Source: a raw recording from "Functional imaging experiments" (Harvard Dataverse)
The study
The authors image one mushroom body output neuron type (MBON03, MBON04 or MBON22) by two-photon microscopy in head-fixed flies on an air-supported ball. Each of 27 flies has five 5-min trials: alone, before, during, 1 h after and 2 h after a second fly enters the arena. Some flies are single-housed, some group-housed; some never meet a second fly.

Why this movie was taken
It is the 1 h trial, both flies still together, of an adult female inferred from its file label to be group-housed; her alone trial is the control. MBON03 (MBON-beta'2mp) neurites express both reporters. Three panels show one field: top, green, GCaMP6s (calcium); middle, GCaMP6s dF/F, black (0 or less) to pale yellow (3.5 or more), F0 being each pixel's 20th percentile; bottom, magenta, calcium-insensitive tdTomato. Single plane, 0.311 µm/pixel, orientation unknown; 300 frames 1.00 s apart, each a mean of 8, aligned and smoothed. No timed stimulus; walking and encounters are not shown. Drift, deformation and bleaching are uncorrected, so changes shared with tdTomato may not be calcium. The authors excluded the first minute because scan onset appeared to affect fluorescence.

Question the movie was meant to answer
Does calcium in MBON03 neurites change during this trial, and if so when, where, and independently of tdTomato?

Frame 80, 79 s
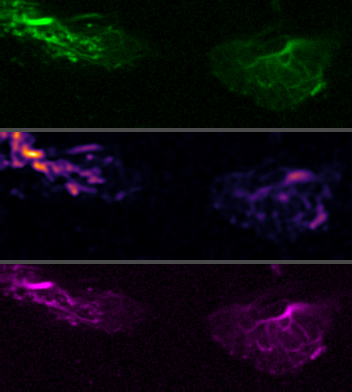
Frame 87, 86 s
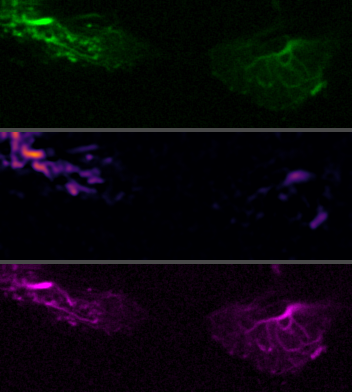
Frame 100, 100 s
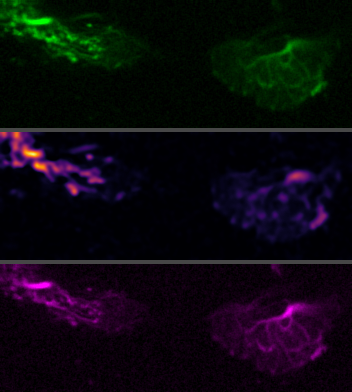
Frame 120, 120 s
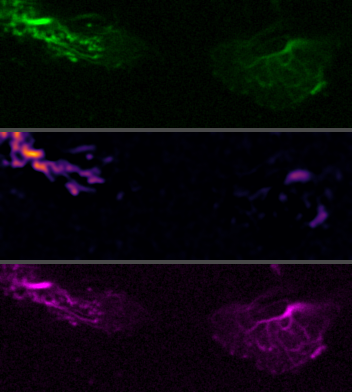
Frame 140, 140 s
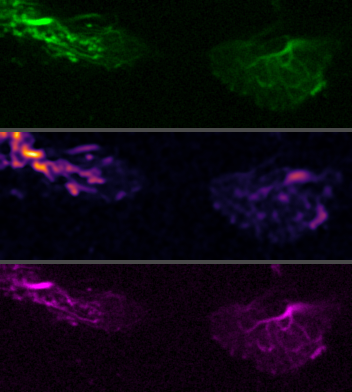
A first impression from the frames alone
Twelve-second calcium plateau shared by both sides, with abrupt start and end and no timed stimulus. The frames and ratio measurements in the notes show the GCaMP6s-to-tdTomato ratio rising from 99 s, staying 25 to 30% up in the arbor (15 to 25% in the fine neurites, 10 to 18% in the beads) until 112 s, then falling together by 116 s, while tdTomato shows no comparable loss. At 103 s the haze fills both the arbor and the fine neurites; at 120 s it is gone. GCaMP6s clears over a second or more, so a step-like plateau of this length needs sustained drive or a neuron that holds an active state. My inference is an up-state shared by both MBON03 cells, set by Kenyon cell or dopamine input, by behaviour or by recurrent feedback. A brief tissue shift near 110 s sits on the plateau, but the level was already high in a steady position at 103 to 108 s.

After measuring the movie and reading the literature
A real 12-second shared rise, cause unknown
In one fly, a memory-related neuron type really raised its calcium by about a third for roughly 12 seconds on both sides of the brain at once, but this is 1 long event among 11 shared rises in her recordings (the other 10 lasted 4-8 seconds), so a special on/off state is not shown and its cause is untested.

Missing first: treadmill and encounter data, voltage, volumetric imaging and other flies were not available, so cause and mechanism are untested. The whole analysis is one fly.

What is seen: the calcium ratio in the right arbor of MBON-beta'2mp climbs by about a third over two seconds, holds for about 12 frames, and decays with a fitted time constant of 3.6 s. Fine left neurites rise about 27% and beads 12-17% at the same time within the 1 s sampling. The rise fills four of four arbor quadrants and shows in plain green images.

Could processing have made it? Averaging 8 raw frames blurs edges by up to 1 s and hides short delays but cannot make a 12 s event. Single-plane imaging could, through focus; yet tdTomato changes only 2.8% and its pattern predicts no rise. The dF/F scaling is not involved, as I used fixed-contrast panels. Background fell meanwhile. The tissue shift at frames 109-112 came after ten seconds of elevation.

How special is it? Among 24 candidate runs in five movies of this fly, 11 meet a shared-rise rule that I set after seeing the data: four in 'before', three in 'during', two here, two at 2 h, none in alone. This event is the only one of the 11 lasting 10 frames or more; the rest last 4-8. A check shows one in 'during'. So the kind repeats in 3 of 4 other movies, the length in 0 of 4.

Two measurements favour the reader's 'up-state': the plateau beats 98% of surrogates in its movie, and this movie's ratio has a second peak. Neither is firm. The first weakens to about p=0.1 over five movies, and the antimode test gives p=0.16, with the peak vanishing when this single event is removed. I therefore hold a range of shared, input-driven fluctuations at about 60%, bistability near 10%, and leave the rest open.

Sustained drive is a reasonable inference for such a long rise. Walking-linked activation of glutamatergic and dopaminergic populations (PMC10168698) and dopamine excitation of this output group (PMC4637407) make behaviour or arousal the economical cause. In the related M6 neuron, persistence was seen in dopamine cells, not M6. The nearest paper on this neuron, PMC8807839, averages spontaneous activity over 60 s; only the second-scale shape is new here.

The source paper was not found; the record does not describe the event. The archive's treadmill and tracking files for this trial would settle the behavioural question.

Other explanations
1. Focus or tissue shift: about 3%. For: correlation dip at frames 109-112, small tdTomato covariation. Against: rise present in matched frames 103-108; tdTomato components predict none.
2. Stray light, gain, display scaling: about 1%. Background fell, tdTomato nearly flat, green panel has fixed contrast.
3. Distinct bistable up-state held by the cell or by recurrent feedback: about 10%. For: flat top, second ratio peak. Against: peak rests on one event; antimode p=0.16; gradual decay; shorter events of similar kind.
4. Walking, grooming, arousal or encounter driving common input: the most economical cause, perhaps 50-60%, but untested because no behaviour is frame-matched. Four shared rises in 'before', with the second fly out of sight, mean that sight of a fly is not required for such rises; alone gave 0 under the strict rule, so absence of any social influence is not shown.
5. One cell seen on both sides: partly possible. The main axon lies on the dendritic side and a minor axon on the other, so beads may mix cells; left fine neurites and right arbor look like separate dendrites (inferred). Co-labelling of MBON04 is not excluded.
6. Residual scan-onset effect: under 2%; it starts at about 99 s.

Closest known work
Nearest: PMC8807839 (opened at passages), the same neuron in males: luminescence after courtship training, inhibition of sleep-promoting cells, and spontaneous activity defined as a mean over 60 s. What is left as new is only the second-by-second shape of one long shared rise in a female.
PMC10168698 (opened at passages): unstimulated rises in glutamatergic and dopaminergic populations with walking; this neuron not isolated in the passages read; walking not available here.
PMC4637407 (opened at passages): dopamine neurons activate the wake-promoting gamma5beta'2a/beta'2mp output group; evoked, not spontaneous.
PMC5800849 (opened at passages): persistent aSP13 dopamine activity after M6 activation, without persistence in M6; a relative of this neuron.
PMC4273437 (opened at passages): anatomy and possible recurrent loops; no plateaus in passages read.
PMC4416108 (opened at passages): required for memory expression; no plateaus in passages read.

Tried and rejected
Corrected from my first version: runs of 19 frames (2 h, frames 122-140) and 15 frames (during, 122-136) are ramps or level changes (step only 1.05 and 1.04) and no longer count; two 'during' runs (168-174, 177-184) have tdTomato-predicted ratios above the actual and are excluded; a 10-frame run in 2 h (199-208) rises 1.28 in the arbor but 1.04 in left fine neurites, so it is not shared. My statement that histograms show no second level was by eye and wrong for this movie.
Motion and background accounts: rejected for the event. Peri-motion lag correlation: 'before' (-0.09, limit 0.08) and 'during' (-0.14, limit 0.13) slightly exceed single-lag shuffle limits; others do not; it has no positive control for behaviour, so nothing is concluded. Ratio correlates with detrended tdTomato at 0.27-0.52 in 5 of 5 movies. Left-right delay: not resolvable at 1 s. Smaller bead changes (slopes 0.28-0.51 in 5 of 5) are not claimed as compartmentalised calcium, since beads mix cells and planes.

